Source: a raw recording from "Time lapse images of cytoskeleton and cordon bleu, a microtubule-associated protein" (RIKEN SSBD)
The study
The authors ask how microtubules affect condensate formation and actin assembly by the actin nucleator Cobl (cordon-bleu) at epithelial junctions, using cell recordings and cell-free assays with purified proteins.

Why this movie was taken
It is a control without Cobl or microtubules, in a set that also includes actin with 100 nM Cobl and actin with Cobl plus 8 uM taxol-stabilized microtubules. There are no cells. Rabbit skeletal muscle actin (1 uM, 20% Alexa Fluor 488-labelled; grey) was mixed as monomers into polymerization buffer at room temperature with 0.5% methylcellulose, on glass coated with inactivated (NEM) myosin to tether filaments. TIRF shows only fluorescence close to the glass. Single panel, 512 by 512 pixels, 0.16 um per pixel (field 82 um); 91 frames, 10 s apart, 0 to 15 min. Time zero is the first frame; the delay since mixing is unknown. Images are lightly smoothed, with one fixed contrast for this movie (gamma 0.85) and no bleach or drift correction, so brightness cannot be compared with other movies.

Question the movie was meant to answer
Without Cobl or microtubules, does actin assemble near the glass over 15 min, and if so, when, where and how much?

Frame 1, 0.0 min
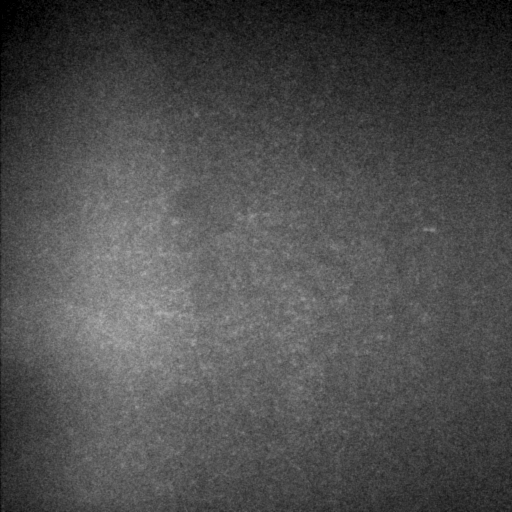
The system is purified muscle actin assembling on its own, with no cell and no nucleator. Actin monomers bind and hydrolyse ATP, and in polymerization buffer they can join into two-stranded filaments. Dimers and trimers fall apart easily, so starting a filament is the slow step. Once a nucleus forms it elongates, mostly at its fast-growing barbed end; from published rate constants, 1 uM actin should add roughly 1.5 um of filament per minute there. Inactivated myosin grips filaments without moving them, and methylcellulose keeps them close to the glass, where TIRF can detect them. Cobl would be expected to speed nucleation, so this control measures how much filament actin makes unaided.

At this moment most of the actin appears unassembled, or at least not held at the surface as resolvable filaments: labelled actin gives a diffuse haze, whose broad unevenness probably reflects illumination rather than local assembly. One short rod, about 2 um long, stands out to the right of centre and is probably an early filament, either grown since mixing or carried over as a fragment. The fainter flecks in the central region could be very short filaments, small oligomers or noise; only growth in later frames can tell.

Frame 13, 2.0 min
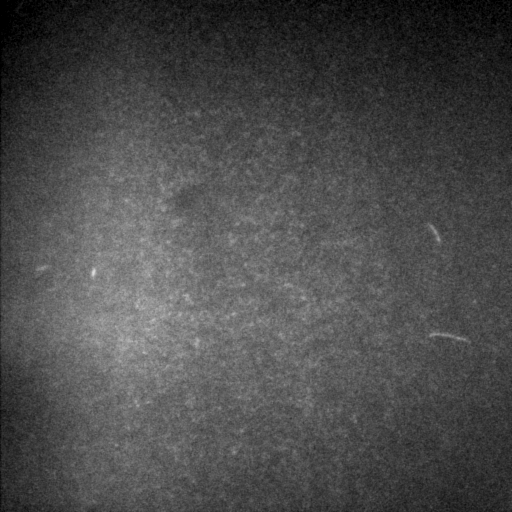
Actin is elongating, but very few filaments have formed, as expected when nucleation limits unaided assembly. The short rod seen at the start is a real filament: it lengthens from about 2 to 3.5 um, swinging to new angles and bending as it does so. It is therefore probably held by the inactivated myosin at only one or a few points, leaving the rest free to fluctuate.

A second filament appears below it between 0.3 and 0.7 min, already nearly 5 um long. That is far too long to have grown there in 20 s, so it probably nucleated in solution and then settled into TIRF range. It reaches about 6.5 um by 2 min, a gain of roughly 1.3 um per minute, close to the expected barbed-end rate.

Two short objects appear on the left by 2 min and could be newly captured filaments, though the compact one could be an aggregate. The central flecks show no clear elongation, which weakens the idea that they are growing filaments.

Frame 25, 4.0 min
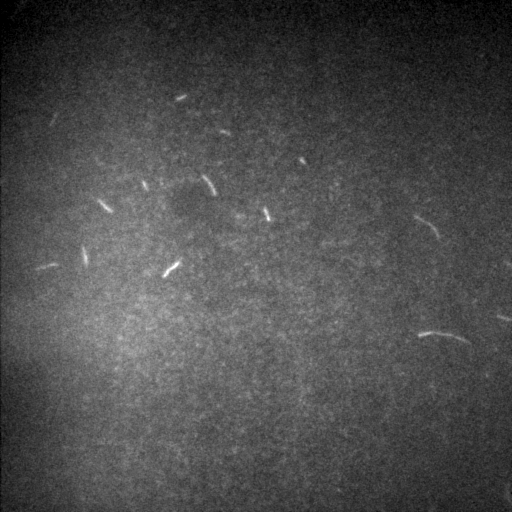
Filaments are now reaching the surface faster than before, rising from four to roughly fourteen, most of them appearing between 2.3 and 3.3 min. Many are already 1 to 3 µm long when first seen, so they probably nucleated in solution earlier and were then caught by the inactivated myosin. The rise therefore reports capture as well as nucleation. Most land in the upper left and centre, while the lower part stays nearly empty despite its haze of labelled actin; patchy myosin coating or chance could explain that.

Once held, filaments lengthen at about 1 µm per minute. The long one at lower right grows from about 6.5 to 8.5 µm almost entirely at one end, probably its barbed end, while its other end stays put. A spot that appears at 2.7 min becomes a rod of about 2 µm. The compact object I suspected was an aggregate doubles to about 3 µm as it shifts and turns, so it is a filament.

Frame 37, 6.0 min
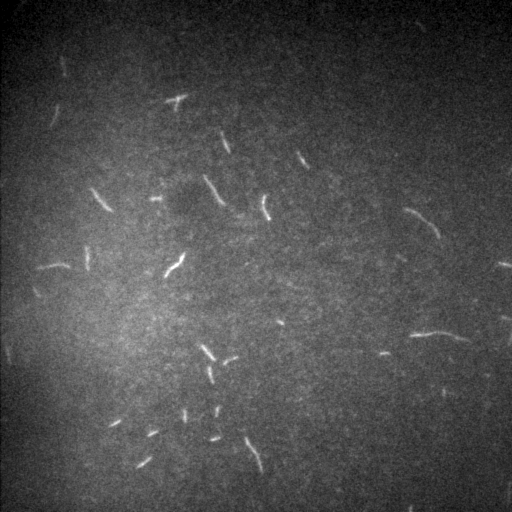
Unaided nucleation and surface capture continue to add filaments, roughly doubling the count from about fifteen to over thirty. A filament about 4 µm long lands in the nearly empty lower region by 4.2 min, within 10 s, so it must have grown largely in solution. Shorter ones follow, with a burst of arrivals between 5.3 and 5.7 min. Myosin there can clearly hold filaments, so a bare patch no longer explains the earlier emptiness; chance or delayed arrival fits better. Some new filaments swing or shift between frames, suggesting few tethers.

Held filaments still gain about 0.7 to 1.1 µm per minute, several mainly at one end: the curved filament at right goes from about 5 to 7.5 µm. With no clear slowing, free monomer is probably not yet strongly depleted, and the growing population reflects more filaments rather than faster elongation. The T shape near the top is not evidence of branching: a second filament first appears lying across an existing one, then shifts.

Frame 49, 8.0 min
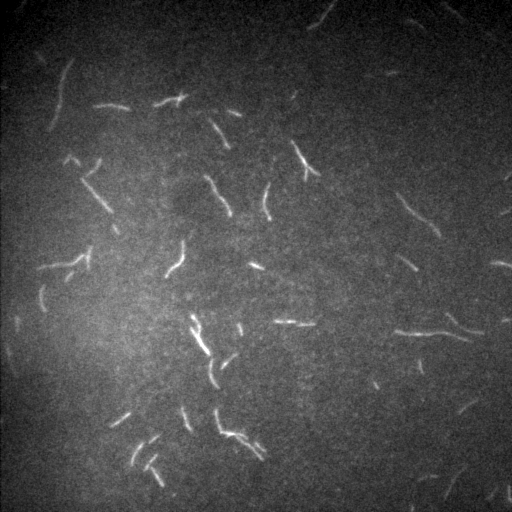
Filament assembly continues without a nucleator. New filaments keep being captured, taking the count from over thirty to roughly fifty-five, while held ones elongate by about 0.7 to 1.3 µm per minute. The long lower-right filament reaches about 12.5 µm, still growing from the same presumed barbed end while its other end stays fixed. Growth still shows no slowing, so assembled filaments have probably taken up only a modest share of the monomer.

Filaments now meet more often. Forks at upper centre by 6.5 min and lower centre by 7.0 min form when another filament appears across an existing one. The lower pair then swings nearly parallel and looks brighter, so this is overlap, perhaps aided by methylcellulose crowding, rather than branching from a filament's side. At upper left, a second filament settles by 7.2 min in line with the growing end of a held one, about 1 µm ahead of it. The gap persists to 7.7 min and closes by 7.8–8.0 min, leaving one continuous line of about 12 µm. The join is no brighter than the rest of the line, so overlap is unlikely; the filaments met end to end and may have annealed.

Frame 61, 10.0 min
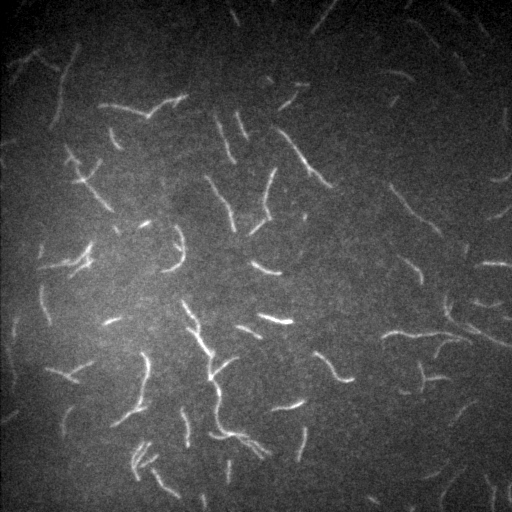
Unaided assembly is still steady. Filaments rise from roughly fifty-five to more than eighty, and held ones still gain about 0.9 to 1.5 µm per minute, so free monomer shows no clear depletion. Late arrivals are longer: an S-shaped filament of about 8 µm lands right of centre at 9.3 min, and one of about 9 µm on the left at 10.0 min. Neither could have grown at the surface in 10 s, so filaments have clearly been elongating in solution.

Contacts are multiplying without branching. In the centre, a separately captured filament comes to touch its neighbour's side, and two others meet end to end by 9.7 min. Right of centre, two filaments lie end to end, slide side by side at 8.3–8.5 min and draw apart again. They form an apparently continuous line of about 8.5 µm at 9.3 min, then collapse by 9.7 min into a brighter bar of about 5 µm that persists. These filaments overlapped and slid together, probably through methylcellulose crowding. The joined line at upper left behaves differently: it stays smooth and evenly bright and grows only at its far end, as expected if its two filaments had annealed.

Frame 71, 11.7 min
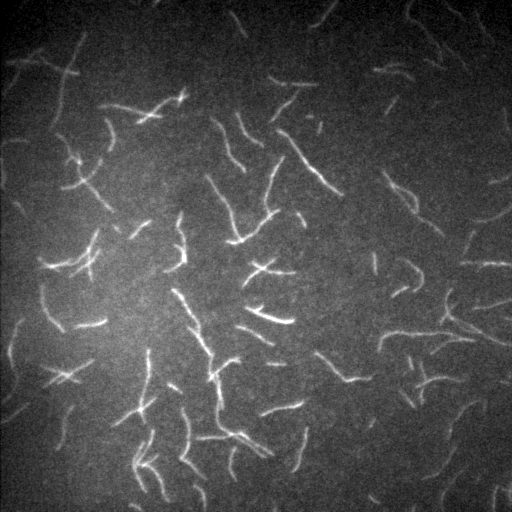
Unaided assembly continues steadily: about a dozen more filaments reach the surface, bringing the count to roughly ninety to a hundred. Held filaments still gain about 1.1 to 1.6 µm per minute. A short filament below centre extends from one end by about 2 µm, while a spot first seen at 10.5 min becomes a rod of about 2.5 µm. Growth is therefore not yet visibly limited by free monomer.

Elongation also shows what the contacts are. At upper left and lower left, bent or Y-shaped contacts become Xs as filament ends pass beyond the meeting points. A branch arising from a filament's side has no free end at its base, so these are crossings. The bent upper-left line is a pair that met only just before 10 min, and its two ends now extend past each other. The older, straight joined line beside it is crossed by a third filament by 10.8 min but remains continuous and evenly bright, so annealing still explains it well. At right, a filament that lands across another at 10.2 min makes a fork, then curves back to meet it again by 11.5 min, closing a loop.

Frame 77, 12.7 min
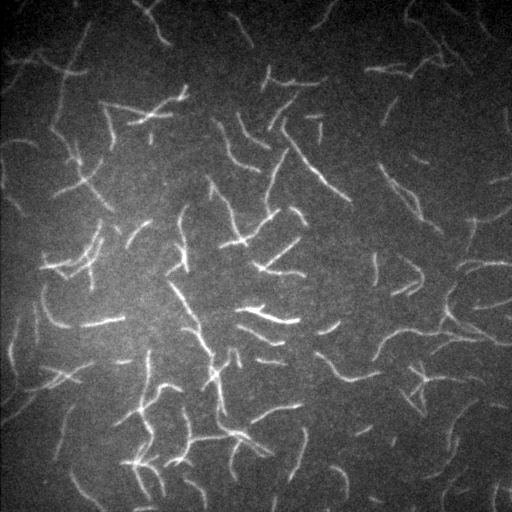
Unaided assembly continues without clear slowing: held filaments gain about 1.0 to 1.6 µm in this minute, so monomer is still not visibly limiting. Roughly ten more filaments reach the surface, bringing the count to just over a hundred. Some are long on arrival: one at the top edge goes from about 3 to 9 µm between 12.5 and 12.7 min, too fast for growth, so the solution is still supplying pre-grown filaments.

Below centre, a filament seems to bend into a sharp hook by 12.0 min and to lose its last 3 µm by 12.2 min, but this is not breakage. The outer piece is a separate filament: it landed as a short rod, unattached, beside the neighbour's swinging tip at 11.2 min, then lengthened while the two touched. When the tips part, each swings freely, and they touch again at 12.7 min. No severing is therefore needed to explain the number of ends.

Near the centre, an X becomes a V between 11.8 and 12.0 min as one filament slides several micrometres along its length, confirming a loose crossing. At lower left, two growing filaments meet by 12.5 min; contact alone does not show annealing.

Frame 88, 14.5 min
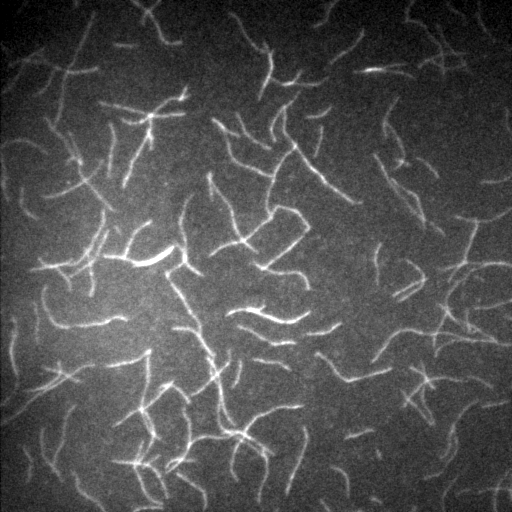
Actin is still assembling unaided. Held filaments lengthen by about 2 µm in 1.8 min, or 0.9 to 1.3 µm per minute, with no clear slowing beyond the spread between filaments, so free monomer shows no clear depletion. About a dozen more reach the surface, bringing the count to roughly 115. One at upper left shows about 5 µm at 13.8 min and over 10 µm at 14.0 min, too fast for growth; it probably settled progressively into TIRF range.

Lateral association is now clearer. At left, a filament lands by 14.0 min; at 14.3 min a curved bar, much brighter than single filaments, appears beside its end, and it is about 7 µm long by 14.5 min. This is probably several filaments side by side, either captured as a bundle or drawn together by methylcellulose crowding; in other work actin bundles above 0.2% methylcellulose without any crosslinking protein (PMC2443286), and this buffer has 0.5%. A fork at upper right also closes into a brighter segment by 13.2 min.

In the centre, elongating ends meet and nearly enclose a polygon by 14.2 min. This network-like pattern arises from independent filaments touching, not from branching.

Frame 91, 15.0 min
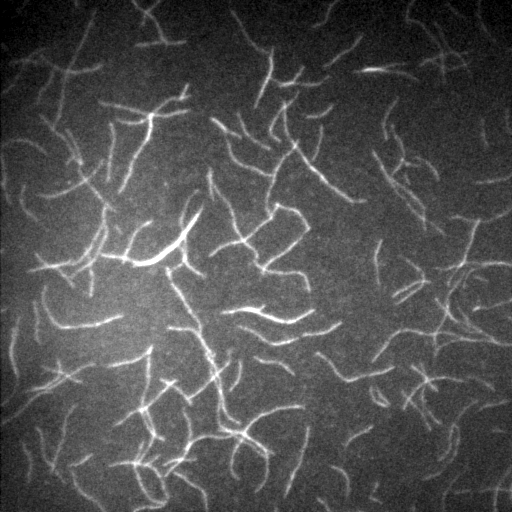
Unaided assembly is still not slowing as the recording ends: held filaments gain about 0.6 to 0.9 µm in 30 s, and a few new arrivals bring the count to roughly 120.

The bright curved bar at left roughly doubles in visible length, from about 7 to 14 µm, by 14.7 min and then holds. That is far too fast for growth, so more of it probably settled into TIRF range. This favours capture of a bundle already formed in solution over assembly of one at the glass.

Loosely held filaments still move. One near the top slides about 3.5 µm along its length until it meets its neighbour, making a T without branching. At lower right, a short rod is replaced by a hairpin by 15.0 min, either one filament folding or two touching.

As a control, actin alone does assemble here, with continuous nucleation and capture but no visible plateau within 15 min. Cobl's effect must be judged against this substantial baseline.

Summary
Purified actin assembles here without a nucleator. Nuclei form slowly, then filaments elongate, mainly at one end, presumably the barbed end. Inactivated myosin holds filaments, often loosely, and methylcellulose helps keep them near the glass.

At 0.0 min one short filament is clear among diffuse labelled actin. About four are visible at 2 min, fourteen at 4 min, more than thirty at 6 min and more than eighty at 10 min. Many appear too long to have grown in place, so filaments form in solution and are then captured. Most held filaments lengthen by roughly 0.7 to 1.6 µm per minute with no clear slowing. Rate constants measured on inactivated myosin predict about 1.5 µm per minute at 1 µM actin (PMC4375888), so free monomer is not visibly depleted. Contacts multiply after about 6 min; most prove to be crossings, overlaps or end contacts, one may be annealing, and none shows clear side branching. By 15.0 min roughly 120 filaments form a loose, partly bundled meshwork. The count rises more slowly after 10 min, although overlaps make late counts less reliable.

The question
Yes: actin assembles near the glass without Cobl or microtubules. It is sparse at 0.0–2.0 min, and visible filaments increase sharply from 2.3 min. The upper left and centre fill first (4.0 min) and the lower region from 4.2 min; by 10.0 min filaments occupy the whole field. At 15.0 min there are roughly 120 in about 6,700 µm², still elongating, with no plateau.

The movie answers whether, when and where clearly for this field, but how much only partly. Counts mix nucleation with capture, overlaps hide filaments, polymer mass is uncalibrated, and the delay since mixing is unknown. The two other actin-alone recordings end with a similar meshwork, but one already holds over a dozen filaments by 2 min, so onset time varies between controls more than the final amount does. This movie cannot show Cobl's effect; that needs the matched movies.

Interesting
1. Bundling without an added crosslinker. A much brighter curved bar appears at left by 14.3 min and reaches about 14 µm by 14.7 min, too fast for growth. It was probably captured from solution, with methylcellulose crowding holding its filaments together; 0.5% exceeds the 0.2% at which actin alone bundled in other work, though at higher actin (PMC2443286). Bright, splayed strands also appear in another actin-alone recording. Moderately sure. Test: vary methylcellulose and measure filament number by intensity steps or electron microscopy.

2. Sliding and zippering without working motors. Two filaments overlap, part, then collapse into a shorter, brighter bar between 9.3 and 9.7 min, and another filament slides lengthwise between 11.8 and 12.0 min. Crowding or diffusion along weak tethers probably drives this; residual active myosin is possible. Sure of the movement, less of its cause. Test: use two-colour filaments, vary crowder and tether density, and inhibit myosin.

3. Possible end-to-end annealing. At upper left two separate filaments line up at 7.2 min, and the gap between them closes by 7.8–8.0 min. The line then stays single and evenly bright until 15.0 min. If the inner end had stayed free it should have grown several micrometres past its neighbour, which is not seen. Annealing would make filaments longer and fewer without adding monomer, so length and number would not report elongation and nucleation alone. Moderate confidence, since a blocked end could look similar. Test: mix two colours of pre-formed filaments and look for striped ones.

